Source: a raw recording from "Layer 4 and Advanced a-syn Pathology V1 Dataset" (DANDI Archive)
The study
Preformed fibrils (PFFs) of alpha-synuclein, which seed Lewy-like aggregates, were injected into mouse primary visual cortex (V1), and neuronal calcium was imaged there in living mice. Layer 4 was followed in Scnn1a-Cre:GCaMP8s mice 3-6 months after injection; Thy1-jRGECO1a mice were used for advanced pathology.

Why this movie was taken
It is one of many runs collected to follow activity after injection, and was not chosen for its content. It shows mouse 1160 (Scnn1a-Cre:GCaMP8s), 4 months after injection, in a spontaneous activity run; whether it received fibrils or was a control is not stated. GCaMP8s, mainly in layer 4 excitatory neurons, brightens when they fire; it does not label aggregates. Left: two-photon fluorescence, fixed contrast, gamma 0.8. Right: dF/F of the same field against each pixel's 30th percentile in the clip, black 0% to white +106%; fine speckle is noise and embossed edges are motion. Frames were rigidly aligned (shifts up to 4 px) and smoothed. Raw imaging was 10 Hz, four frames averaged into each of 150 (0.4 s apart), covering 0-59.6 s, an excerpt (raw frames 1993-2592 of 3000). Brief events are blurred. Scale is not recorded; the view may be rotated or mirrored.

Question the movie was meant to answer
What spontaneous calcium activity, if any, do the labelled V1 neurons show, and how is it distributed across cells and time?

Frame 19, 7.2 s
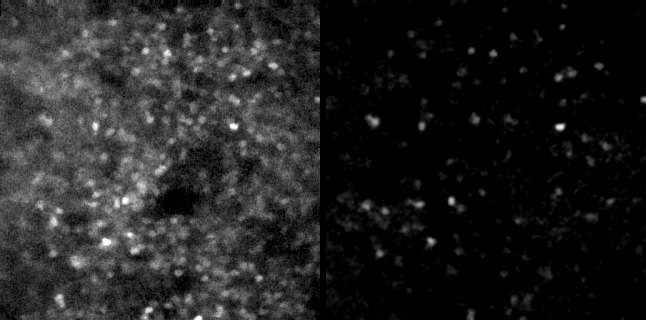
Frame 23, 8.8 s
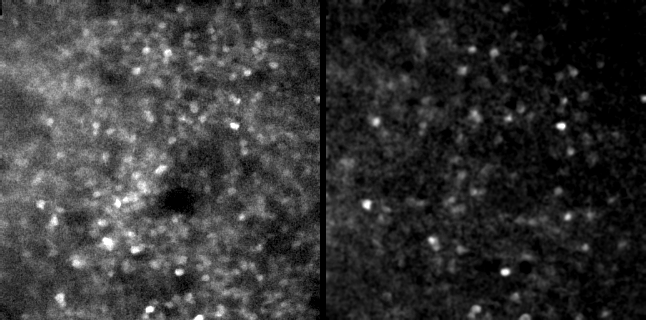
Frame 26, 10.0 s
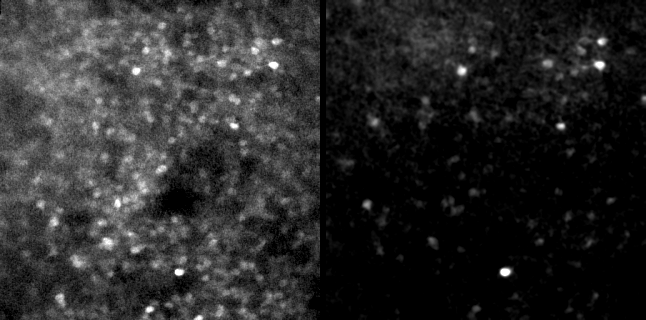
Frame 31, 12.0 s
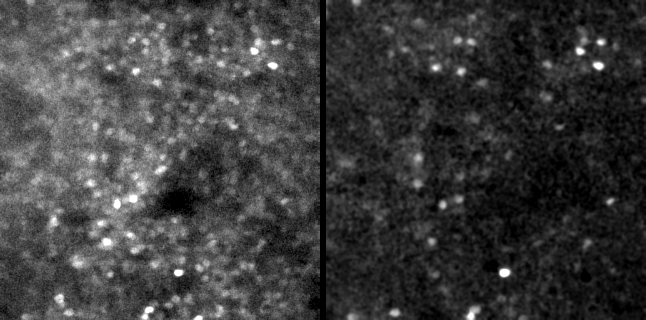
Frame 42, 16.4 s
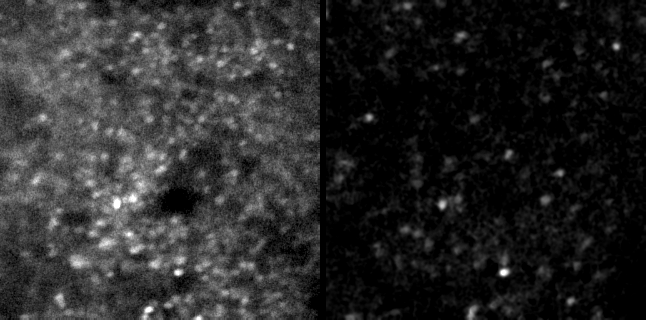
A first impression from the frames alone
Each visible tissue movement is followed within about 1-2 s by a field-wide fall in neuropil light. Seen: cells look smeared or embossed at 6.8 s, slightly blurred at 19.2-19.6 s, stretched at 37.6 s and diagonally smeared at 58.0 s. The neuropil lows begin just after each one (7.2-7.6, 20.0-22.4, 38.8 to about 46 and 59.2-59.6 s). The earlier notes treated movement and lows mostly separately; their repeated order is the new point. Known: arousal and running usually raise much V1 activity, so a fall after movement is not the simplest expectation, and movement can also change blood volume and focal depth. Inference: this could be a state-linked withdrawal of layer 4 input, delayed vascular absorption of light, or an axial shift. Four episodes in one minute are few, and smaller dips at 24.4, 26.0 and 29.2 s lack clear movement.

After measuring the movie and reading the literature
Brain jolts are often followed by dimmer neuropil
In one mouse, all four obvious brain jolts in a one-minute clip were followed within about 1.2 seconds by a drop in the diffuse calcium glow between visual cortex cells while the cells stayed in focus, but similar drops also came without jolts, the pattern was weaker in other clips, and its cause is untested.

The tests that would settle the cause cannot be run: there is no running, pupil or vessel record and no calcium-insensitive label, and only 600 of 3000 raw frames of this run are here. What can be tested is the timing.

After undoing the display curve, I measured the diffuse light between cells and, separately, tissue movement from blur and from edge shifts. All four named jolts are real. Neuropil is normal or slightly high during each, then drops to 0.80, 0.78, 0.83 and 0.72 of its median about 1 s later. Shifting the movement times, or picking other frames with the same starting level, does not reproduce this (p=0.0002 each). But this is the movie where the pattern was noticed, and without the last event, cut off by the clip end, p is 0.05.

'Each' is too strong. Four of five blur events have a deep fall, and several smaller shifts have none. In reverse, 4 of 6 lows follow a blur (1.8 expected, p=0.058), and the low at 42 s is as deep without one. The long low from 38.8 to 46 s is several dips.

One other recording of this mouse shows a smaller fall (0.940, n=5), while the recording at 5 months has two events and proves nothing (p=0.38). Pooled, the two give p=0.001, but 0.07-0.10 at stricter blur cuts and 0.54 with large shifts only. The three other mice hardly jolted, so the claim stays with one mouse.

During the main movie's lows the same cells remain in focus. After the jolts the haze loses 10-29%, the contrast of static cells 2-13%. A focal shift therefore fits poorly and a blood-volume shadow, which should dim both, explains only part. Against this, cell contrast fell as much as haze in two lows of the other recording, and lows without a jolt show the same haze-over-cell difference. So it describes lows in general and does not show that movement caused them. Averaging, alignment and fixed contrast cannot dim later, sharp frames.

I favour a brief fall in network calcium after movement or arousal, at about even odds; chance alignment and blood volume remain serious. Withdrawal of thalamic input is untested.

The nearest known result, opened, is PMC5883328: running and pupil dilation first depolarize and then hyperpolarize mouse V1. What is left as new is small: a tissue jolt as marker, a lag near 1 s and layer 4 neuropil. GFP controls in PMC12119086 show why a control label is needed. The record says nothing on this, no source paper was found, and the injection is unknown, so no link to alpha-synuclein can be drawn.

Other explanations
Chance alignment with ongoing neuropil fluctuations: about 22%. For: few events, discovery movie, p=0.05 without the last event, lows without movement, no effect at jumps of 3 px or more outside it. Against: both nulls in the main movie, and rec_16239017.
Vascular absorption as main cause: about 17%. For: GFP controls show blood-volume artefacts in V1 two-photon imaging around locomotion; static-cell contrast does fall up to 13%, and as much as haze in two lows. Against: larger haze loss in the others; fast recovery at 8.0-8.4 s; the GFP artefact at locomotion onset in L2/3 was about +1%. Vessel width could not be measured because the dark spot is at the display floor.
Axial shift or deformation: about 9%. For: real movement just before. Against: same cells in focus during the lows. A change of out-of-focus haze alone is not excluded.
Processing artefact (blur, averaging, alignment, display scaling, excerpt): about 2%. Averaging four raw frames and rigid alignment can blur or shift a frame but not dim later sharp frames; contrast is fixed; clipping in the neuropil mask is 0.01%. Averaging does hide the true lag below 0.4 s. The excerpt (600 of 3000 raw frames) limits the count and cuts off the last low.

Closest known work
Nearest: PMC5883328 (opened), widefield voltage imaging in mice; in V1 locomotion first depolarizes then hyperpolarizes the baseline, with similar effects for pupil dilation. Same: V1 baseline, slight rise then fall. Differs: voltage, measured running, filters over seconds to more than 10 s. Left as new: only the tissue jolt as the marker, the roughly 1 s lag and layer 4 GCaMP8s neuropil, in one mouse.
PMC12119086 (opened): GFP controls show haemodynamic signals and detectable brain motion at locomotion onset in V1. Differs: L2/3 onset response is a rise of about 1%; a delayed transient dip is reported in L5 in closed loop; layer 4 is not reported in the passages read.
PMC5030095 (opened): V1 L2/3 and L4 two-photon; excitatory neurons largely unresponsive to locomotion in darkness. Differs: somata, neuropil removed.
PMC8643497 (opened): alpha-synuclein seeding with two-photon imaging, separates whisking from stationary epochs; no neuropil fall in passages read.
PMC5519560 (not opened, abstract): V1 neuropil noise correlations coherent over distance.

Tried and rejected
Whole-frame correlation and residual shift after alignment: too insensitive to movement. Simple high/low frequency power rises when haze falls, so it was replaced by a cross-spectral transfer ratio. That ratio still correlates with neuropil at lag 0 in most movies, hence the starting-level-matched null and the edge-shift measure. Lagged correlation of blur and neuropil also dips at positive lag in two movies of other mice without real jolts, so I do not use it as evidence. Dark-spot area as a vessel measure: spoiled by the display floor. Focus change as main cause: not supported by structure correlation. The first reader's 38.8 to about 46 s low is several dips, with recovery to 0.94 and 1.00 between; those at 42 and 45 s have no movement before them.

